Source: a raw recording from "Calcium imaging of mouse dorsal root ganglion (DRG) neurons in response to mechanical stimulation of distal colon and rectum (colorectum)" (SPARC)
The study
The authors image whole DRGs, ex vivo and still connected to the colorectum, while stimulating the colorectum mechanically (distension, mucosal shear) and then chemically, to characterise colorectal sensory neurons and map where they lie.

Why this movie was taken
It is one of many routine recordings across ganglia, mice and stimuli, not chosen for what it shows. S1 DRG, female mouse, 19.7 weeks, zymosan group. VGLUT2 sensory neurons express GCaMP6f (brighter when calcium rises); widefield. The stimulus, read from the file name, is fluid flow along the colorectal lining; onset times are not recorded. Only a small share of a ganglion's neurons serve the colon. Top: fluorescence as deposited, reduced in size. Bottom: same field, aligned, each spot's rise over its baseline relative to its surroundings (black none, white 4%), lightly smoothed in space and time. The bottom panel hides field-wide changes; focus shifts, movement or drifting debris can light it up, and rings or crescents during shifts are probably dust. 175 frames, 0 to about 35 s (timing inferred from this mouse's other recordings); one frame in 12 kept, so brief events can be missed. Scale unknown.

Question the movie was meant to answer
Do any neurons in this ganglion change calcium during the recording with mucosal shear, and if so, which and when?

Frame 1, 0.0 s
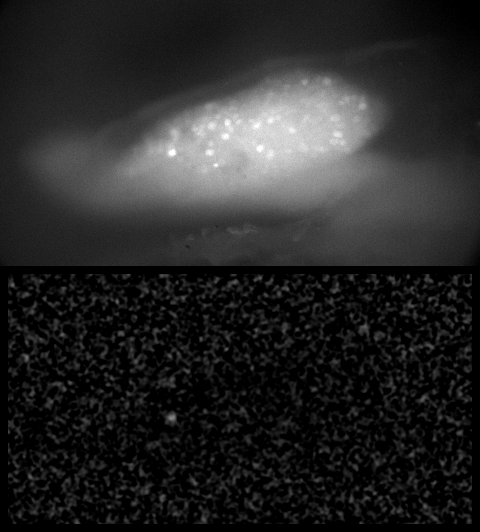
This is a whole S1 dorsal root ganglion, the cluster of cell bodies whose axons run from pelvic targets, including the colorectum, to the sacral cord. Sensory endings in the gut wall convert force into current through mechanically gated channels. If spikes form, they travel along the axon and can invade the soma, where voltage-gated calcium channels open and GCaMP6f brightens within a fraction of a second, then dims over roughly a second as calcium is cleared. VGLUT2 marks most glutamatergic afferents, so skin, muscle and bladder neurons are labelled too. Flow along the lining should engage only the few colonic afferents sensitive to light shear; zymosan, an inflammatory agent, may have altered their excitability.

At the start the ganglion looks largely quiet. Several dozen round somata stand out from a hazy glow of deeper, out-of-focus cells and fibres, but resting brightness mixes reporter level, depth and basal calcium, so bright does not by itself mean active. One exception is likely: the brightest soma, at the tapering end of the visible cluster, sits about two percent over its own baseline. In a distension recording of this same layer, that soma starts barely above its surroundings and then brightens by at least a quarter while its neighbours do not, so much of its glow here probably reports calcium that is already raised. Ongoing firing, slow recovery from earlier stimulation, or poor calcium control could each hold it there.

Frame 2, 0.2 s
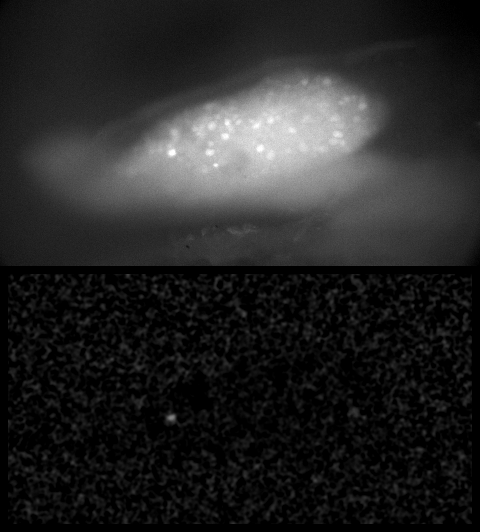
The ganglion stays quiet over this fifth of a second, and the brightest soma at its tapering end keeps its small elevation of about two percent, neither clearly climbing nor falling. The persistence makes a chance flicker less likely, but temporal smoothing links neighbouring frames, so it is only modest support. A single-spike transient caught late in its decay should have begun to dim, though 0.2 s is short against GCaMP6f's roughly one-second decline. Steady low-rate firing could hold calcium at this level, since each spike would add calcium before the last load is cleared. Slow bleaching or a focus offset would look just as flat.

No other soma rises convincingly above the background noise; a very faint patch near the somata at the opposite, blunt end is too weak to count. Nothing yet indicates that afferents have been recruited by shear, and whether flow has started is unknown.

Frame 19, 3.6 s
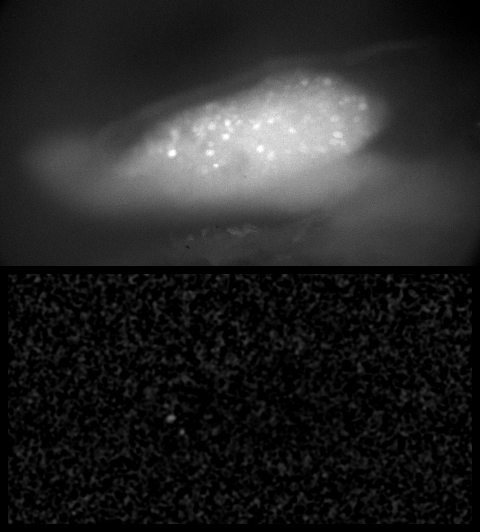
The ganglion shows no clear recruitment of afferents over these 3.4 s. The brightest soma, at the tapering end, stays about two percent above its baseline, within its own flicker. The tail of a single brief transient is unlikely, since with GCaMP6f it should largely have faded within a second or two. Tonic firing, with calcium entry balancing clearance, could hold this plateau, as could slow clearance of a large earlier load. Other bright somata show no matching offset, so bleaching or a focus change shared by the tissue explains it less well.

A small spot beside this soma emerges at 3.6 s, at about one and a half percent. It is smaller than a cell body and matches no soma here, but a distension recording of the same layer shows a stronger rise at the same place in the tissue. A real but small source, perhaps a process or the visible part of a deeper cell, is therefore more likely than drifting debris. In the hazy flank below the somata, a fainter rise of just under one percent comes and goes around 3 s. The faint patch near the blunt end flickers until about 1.6 s without developing. Either flow has not begun, or it has not driven a clear calcium rise in the resolved cells.

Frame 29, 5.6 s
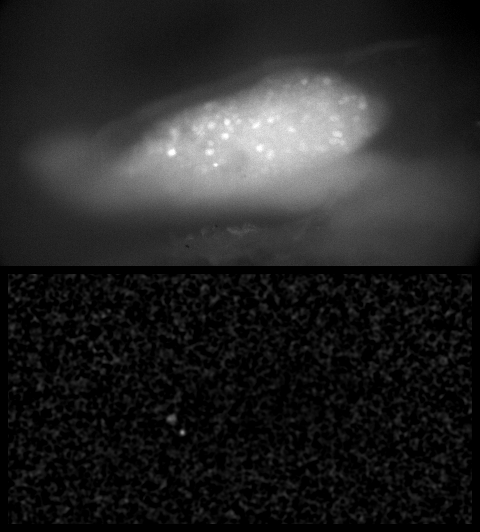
A small site beside the brightest soma is the clearest changing source in the ganglion. Its signal dips to about one percent near 4.4 s without disappearing, climbs again to about 2.6 percent near 5.2 s, and is still up at 5.6 s. The climb takes under a second, as calcium entry during a few spikes might, but a rise that does not return to baseline between peaks fits repeated or prolonged entry better than isolated single spikes. The source lies at the same place in the tissue as one that rises in another recording of this layer, and it does not follow the small tissue movements, so a speck flickering with motion is unlikely. It is smaller than the neighbouring somata and has no clear cell body in the raw image, so it could be a process, a small dim cell or part of a deeper neuron.

The brightest soma weakens slightly, from about two percent toward 1.7, with no sharp steps. That smooth decline fits slow calcium clearance better than a burst of resolvable spikes. No other soma responds, and with flow onset unknown, neither signal can be tied to shear.

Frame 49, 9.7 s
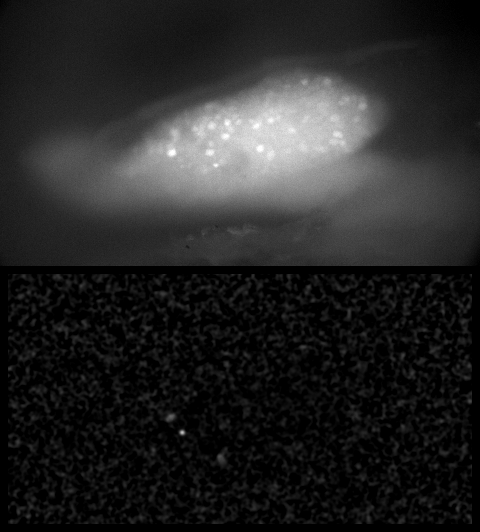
Two weak rises appear in the ganglion, one after the other, in different places. The first lies beside the lower cluster of somata at the blunt end. It climbs from 5.8 s, peaks near 6.3 s at just over one percent, and then sinks slowly, still faintly up at 9.7 s. The tail is long for a few spikes, the patch is broader than a soma, and it lies on a steep brightness edge and partly follows small tissue movements, so movement may contribute. The second begins in the hazy flank, faint by about 8 s and clear through 9.7 s at a little over one percent. It is soma-sized and does not follow the movements. In other recordings of this ganglion the same spot in the tissue brightens more strongly, so a deep or dim neuron is the likeliest source.

The small site beside the brightest soma swings repeatedly, to 3.4 percent at 7.6 s, down to 1.9 at 8.4 s and up to 3.7 at 9.3 s, which fits repeated calcium entry in a small structure. The brightest soma continues its smooth decline, to about 1.5 percent. These unsynchronised signals do not show recruitment by shear.

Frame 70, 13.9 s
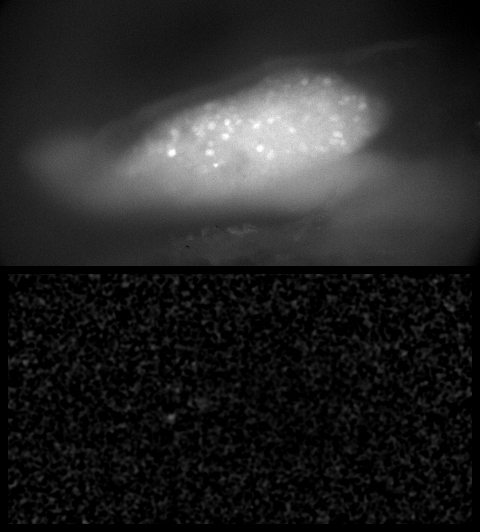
The ganglion grows quieter over these four seconds, as its active sources subside and no resolved soma clearly responds. The source in the hazy flank reaches about 1.6 percent near 10.5 s, dips, recovers partly, and is lost by about 13 s, some four and a half seconds after it became clear. It keeps its place throughout, which speaks against drifting debris. That is long for one spike with GCaMP6f, so a deep or dim neuron probably had prolonged calcium entry, from a burst or from slow release and clearance, although no soma is resolved there at this focus.

The small site beside the brightest soma falls smoothly from about three percent at 9.7 s to one percent at 10.9 s and reaches the noise by about 11.5 s. That decline, over one to two seconds, is close to ordinary calcium clearance. The weak patch beside the lower blunt-end cluster also ends, by about 10.5 s. The brightest soma goes on sinking unevenly, near 1.2 percent by 13.9 s. A faint haze among nearby somata appears only at the end and is too diffuse to count. Nothing here indicates recruitment by shear.

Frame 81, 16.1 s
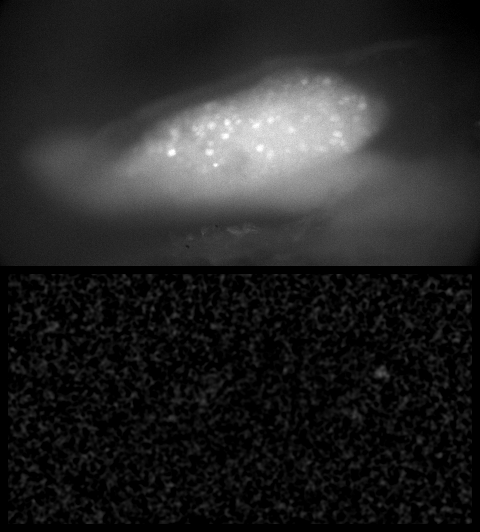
A weak calcium transient is probably under way at the blunt-end margin, just beyond the resolved somata. The signal emerges by 14.7 s, peaks near 15.3 s at roughly two percent, and is fading but still visible at 16.1 s. A rise over about half a second and a slower fall would fit a neuron firing a few spikes and then clearing its calcium. This is a new site, well away from the patch that brightened near 6.3 s. No cell body is resolved there at this focus, but in a second shear recording of the ganglion, taken at another focus, a dim cell body lies at this place in the tissue and brightens to at least four percent. That makes a deep neuron more likely than a movement of the steep tissue edge. The earlier patch, beside the lower cluster of somata, is faintly back from 14.3 s.

The brightest soma is down to about one percent, still declining without steps. With flow onset unknown, a single weak source does not show recruitment by shear.

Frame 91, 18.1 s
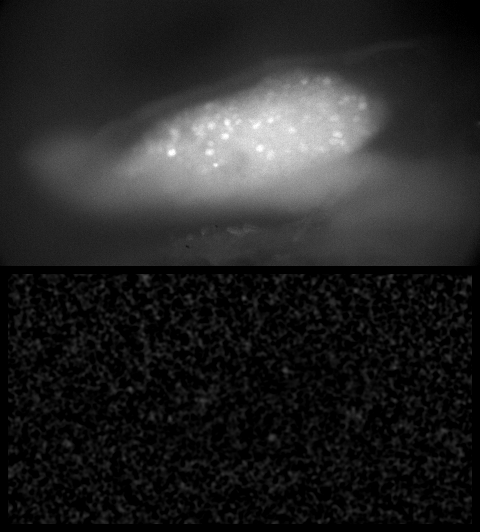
The source at the blunt-end margin finishes its decline, shrinking to a weak spot by 16.5 to 16.9 s and lost in the noise by about 17.6 s. From its peak near 15.3 s, that is a fade of roughly two seconds, compatible with a deep neuron clearing calcium after a few spikes. The fainter patch beside the lower cluster of somata goes on after this source has gone, so the two are separate; because the patch partly follows small tissue movements, it is the weaker candidate for calcium.

Among the somata near the tapering end, the faint haze noted earlier stays slightly up, under one percent, throughout. It is broader than one soma, no resolved cell rises with it, and it tracks small displacements of the tissue, so movement explains it better than an out-of-focus neuron. The brightest soma keeps declining, now at or just under one percent. A compact spot begins to show at 18.1 s within the lower part of the cell-body cluster, still too new to interpret. Nothing here indicates recruitment by shear.

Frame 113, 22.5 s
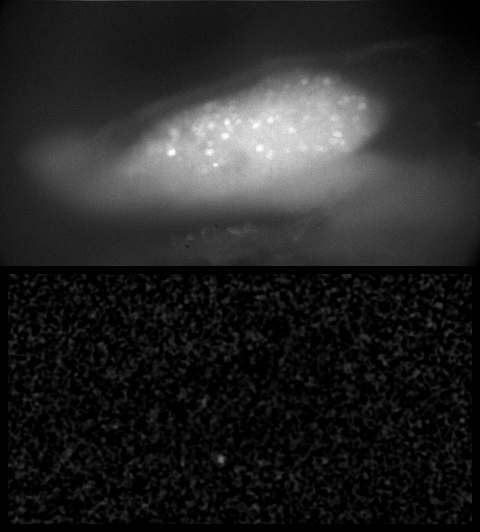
Two compact sources brighten in turn. The first, in the lower part of the cell-body cluster, rises to about two percent near 18.7 s and is gone by about 19.5 s, a brief time course that would fit one or a few spikes followed by clearance. It matches no distinct soma here, but two recordings of the ganglion at another focus also show rises at this place in the tissue, so a dim or deep cell is plausible.

The second is the source in the hazy flank, at the same place as before. It is faint at 20.9 to 21.3 s, clear by 21.7 s and near 1.9 percent at 22.1 to 22.5 s. A rise spread over about a second suggests repeated spikes or prolonged calcium entry rather than one spike. In a second shear recording at another focus, a dim cell body is visible at this spot and brightens to at least four percent, which favours a deep neuron over a focus change or camera artefact.

The patch beside the lower cluster at the blunt end and the haze near the tapering end waver, as tissue movement would make them do. The brightest soma sinks into the noise by about 20 s. With flow onset unknown, these separate sources do not show recruitment by shear.

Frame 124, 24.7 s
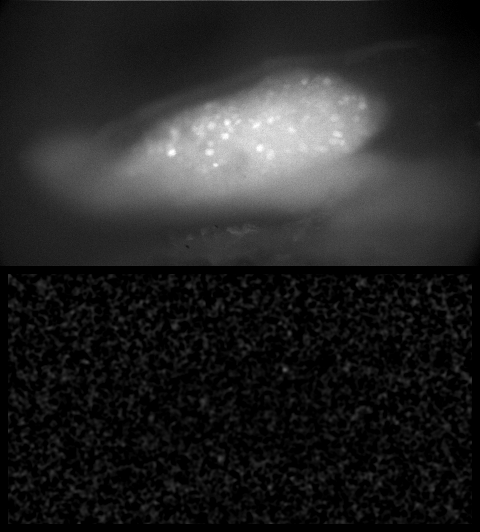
The source in the hazy flank subsides unevenly. Its signal drops from almost two percent to about 1.3 by 22.9 s, is near one percent at 23.7 s, recovers to about 1.5 at 24.1 s and is near 1.1 at 24.5 s, without reaching the noise. The first drop, over about a second, would fit a deep or dim neuron clearing calcium after a few spikes, but the lasting plateau means that calcium entry probably continued. The site stays soma-sized and fixed in the tissue, and it barely follows the small movements, so a local focus change explains it poorly. The small dips and returns are no larger than the flicker between neighbouring frames and should not be read as single spikes.

Within the cell-body cluster, a pinpoint shows near 23.7 s and again near 24.7 s but not between. It is too small and intermittent to count as a somatic transient. No resolved soma rises, including the brightest one, which is nearly at its baseline, so there is still no sign of recruitment by shear.

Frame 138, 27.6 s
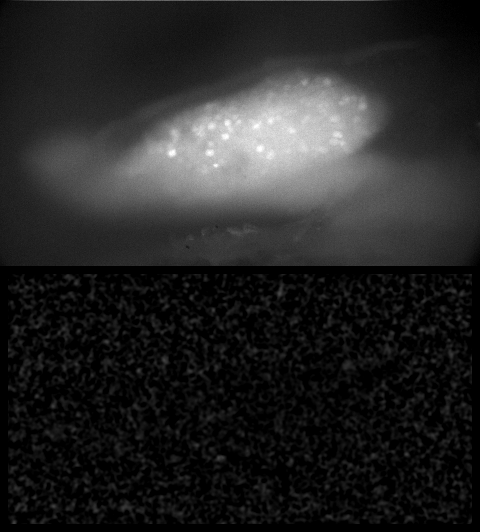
The ganglion is at its quietest so far, with no convincing calcium transient in any resolved soma over these three seconds. The brightest soma has reached its baseline, ending a decline that lasted about 25 s. The pinpoint within the cell-body cluster is gone by 25.1 s, faster than a somatic GCaMP6f signal usually decays, which supports treating it as noise.

The source in the hazy flank is lost by about 25.7 s, but a weak spot is back in the same place at 27.4 to 27.6 s. Because this site is fixed in the tissue and brightens in other recordings of the ganglion, renewed weak activity in a deep neuron is more likely than a camera artefact. The haze among somata near the tapering end is faintly present until about 27 s and then fades as the tissue shifts slightly, again without a cell outline. A faint patch among the blunt-end somata at 27.6 s barely exceeds the noise.

If flow has begun, it has not visibly recruited the resolved neurons. Afferents outside the focal plane, or rises too small to detect, remain possible.

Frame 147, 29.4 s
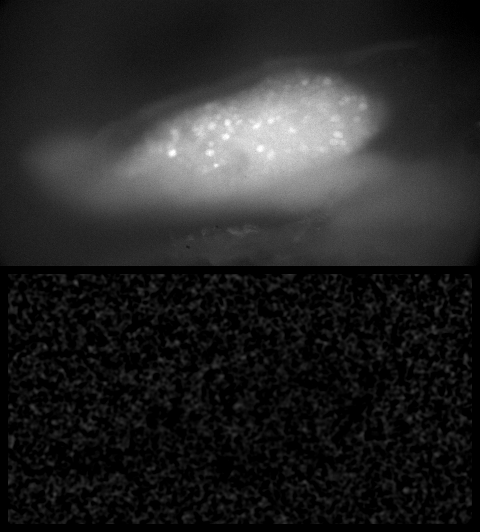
The ganglion stays quiet, and its last two weak signals fade. The source in the hazy flank holds at about one percent from 27.6 to 28.2 s and is lost in the noise by about 28.6 s. It is one of the weakest and shortest of this source's rises, lasting about a second, which would fit one or a few spikes in a deep neuron; temporal smoothing accounts for part of the width. No cell body is resolved there at this focus, so the number of spikes cannot be read from it. The faint patch among the blunt-end somata also lingers to 28.2 s and then disappears, with no clear soma outline.

From 28.6 to 29.4 s, no resolved soma rises convincingly, including the brightest one, and the haze near the tapering end is gone. If shear is acting on the colorectum, it is not driving a detectable calcium response in the resolved somata. Colonic afferents may be few, out of focus or below threshold, or flow may not be on.

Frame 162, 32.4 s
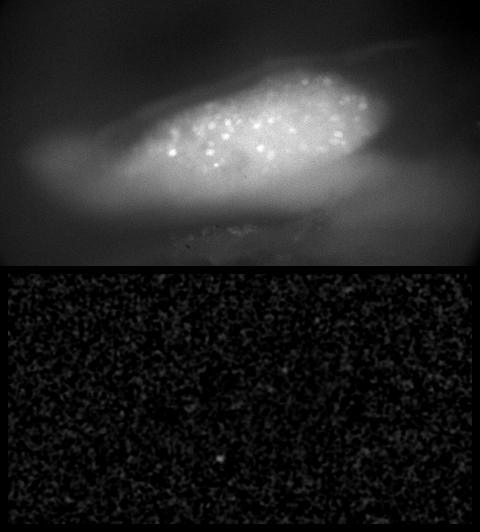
The source in the ganglion's hazy flank brightens once more, at the same place as its earlier rises. It is at noise level through 31.0 s, about one percent at 31.4 to 31.8 s and near 1.8 percent at 32.4 s. A rise spread over a second suggests repeated spikes or prolonged calcium entry, outpacing clearance, rather than one spike. Several separate rises at one fixed, soma-sized spot, in a place that also brightens in other recordings of this ganglion, make an intermittently active deep or dim neuron the best explanation, although no cell body is resolved at this focus.

Within the cell-body cluster, two fainter spots show from about 30 to 31 s. One is a pinpoint that flickers on and off. The other lies on a resolved soma and stays slightly raised, under one percent, but that soma's brightness follows small tissue movements, so I do not count it as a response. The brightest soma stays flat. With flow onset unknown, one intermittent source does not show recruitment by shear.

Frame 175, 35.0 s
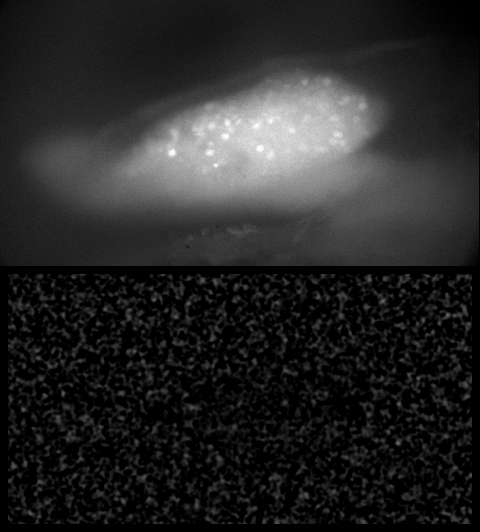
The resolved somata end the recording quiet, while the source in the hazy flank subsides without any of them joining in. Its signal falls from almost two percent near 32.6 s to about 0.8 by 33.4 s, then lingers near one percent to the end instead of vanishing. The fast first part, over about a second, would suit a deep or dim neuron clearing calcium after a few spikes; the remainder suggests continued weak calcium entry. The stronger grain at 35.0 s covers the whole field, so it is noise, probably from less smoothing at the last frame, not activity.

Over the whole movie, no resolved soma shows a convincing new calcium transient. The brightest one declined smoothly for about 25 s, far more than other bright somata, so bleaching does not explain it and slow recovery from raised calcium probably does. The flank and blunt-end margin sources are probably deep neurons, because the same spots brighten in other recordings of this ganglion, but their weak rises are not synchronised. With flow onset unknown, this shows no detectable recruitment by shear, but cannot exclude responses that were out of focus or too small.

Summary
Sensory endings in the colorectum turn mechanical force into current through mechanosensitive channels. Spikes that reach the soma in the S1 ganglion open voltage-gated calcium channels, and GCaMP6f brightens, then dims as calcium is cleared. Here, several dozen somata are resolved above the glow of deeper cells and fibres, and none shows a convincing new transient in 35 s.

The brightest soma starts about two percent above its baseline and declines smoothly, reaching the noise by about 20 s and its baseline by about 25 s. A spot smaller than a cell beside it rises and falls repeatedly from 3.6 to about 11.5 s, up to 3.7 percent. A soma-sized source in the hazy flank brightens at 8-13, 21-25.5, 27.4-28.5 and from 31 s to the end, at most 1.9 percent, with a fainter rise near 3 s. A different source at the blunt-end margin brightens once (14.7-17.6 s, two percent), and a compact spot in the lower cell-body cluster once (18.1-19.5 s, two percent). A broad patch beside the lower blunt-end cluster (5.8-10.5 s and on and off from 14 to 23 s) and a haze near the tapering end partly follow tissue movement. None of these sources matches a resolved cell body at this focus.

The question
Partly answered. Calcium probably changes in a few cells, but no group rises together and nothing can be tied to shear, because flow onset is unknown. The best candidates are the flank source (clear at 22.5 and 32.4 s) and the blunt-end margin source (peak near 15.3 s): both spots brighten more strongly in other recordings of this ganglion, displaced with the tissue, so camera faults or dust on the optics are unlikely. The small spot (5.6 and 9.7 s) also recurs, but its identity is unclear. The frame at 27.6 s shows the nearly quiet state. A related study from a similar preparation counted transients that rose three percent within 200 ms (PMC6513768); no signal here does so, though smoothing and the sparse frames would blunt fast events. Colonic afferents that were out of focus, weak or brief could have been missed. The same study found few colorectal afferents in S1 (8.3 percent of 791), about a fifth of them responding to shear but not distension.

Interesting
1. The flank source rises at least four times, each for one to five seconds, and the margin source once. Dim cell bodies are visible at both places in a shear recording at another focus, where both reach at least four percent. Intermittent spontaneous firing in deep neurons is the likeliest reading; slow rises could also reflect calcium release from stores. Confidence is moderate that they are cells, low that they are firing, and low for any link to shear. Refocusing on them, no-flow recordings, and blocking spikes with tetrodotoxin (some afferents resist it) would test this.

2. The brightest soma fades by about 1.8 percent while other bright somata change by less than half a percent, so uniform bleaching does not explain it. In a distension recording of the same layer it begins barely above its surroundings, then brightens by at least a quarter and stays bright. If that recording came first, as the file names suggest, this neuron may still be clearing, or failing to clear, a large calcium load, and may be distension-sensitive or damaged. Confidence is moderate to high that the decline is real, moderate that it is calcium, and low for the cause. Recorded stimulus times and repeated rest periods would separate these.

3. Resolved somata stay mostly quiet although the mouse belongs to the zymosan group. Inflammation may not have caused frequent ongoing firing in these cells, most of which probably do not serve the colon. Confidence is high for the quiet, low for its meaning. Retrograde labelling from the colon, graded stimuli with recorded onsets, untreated controls, and a final potassium challenge to confirm responsiveness would help.

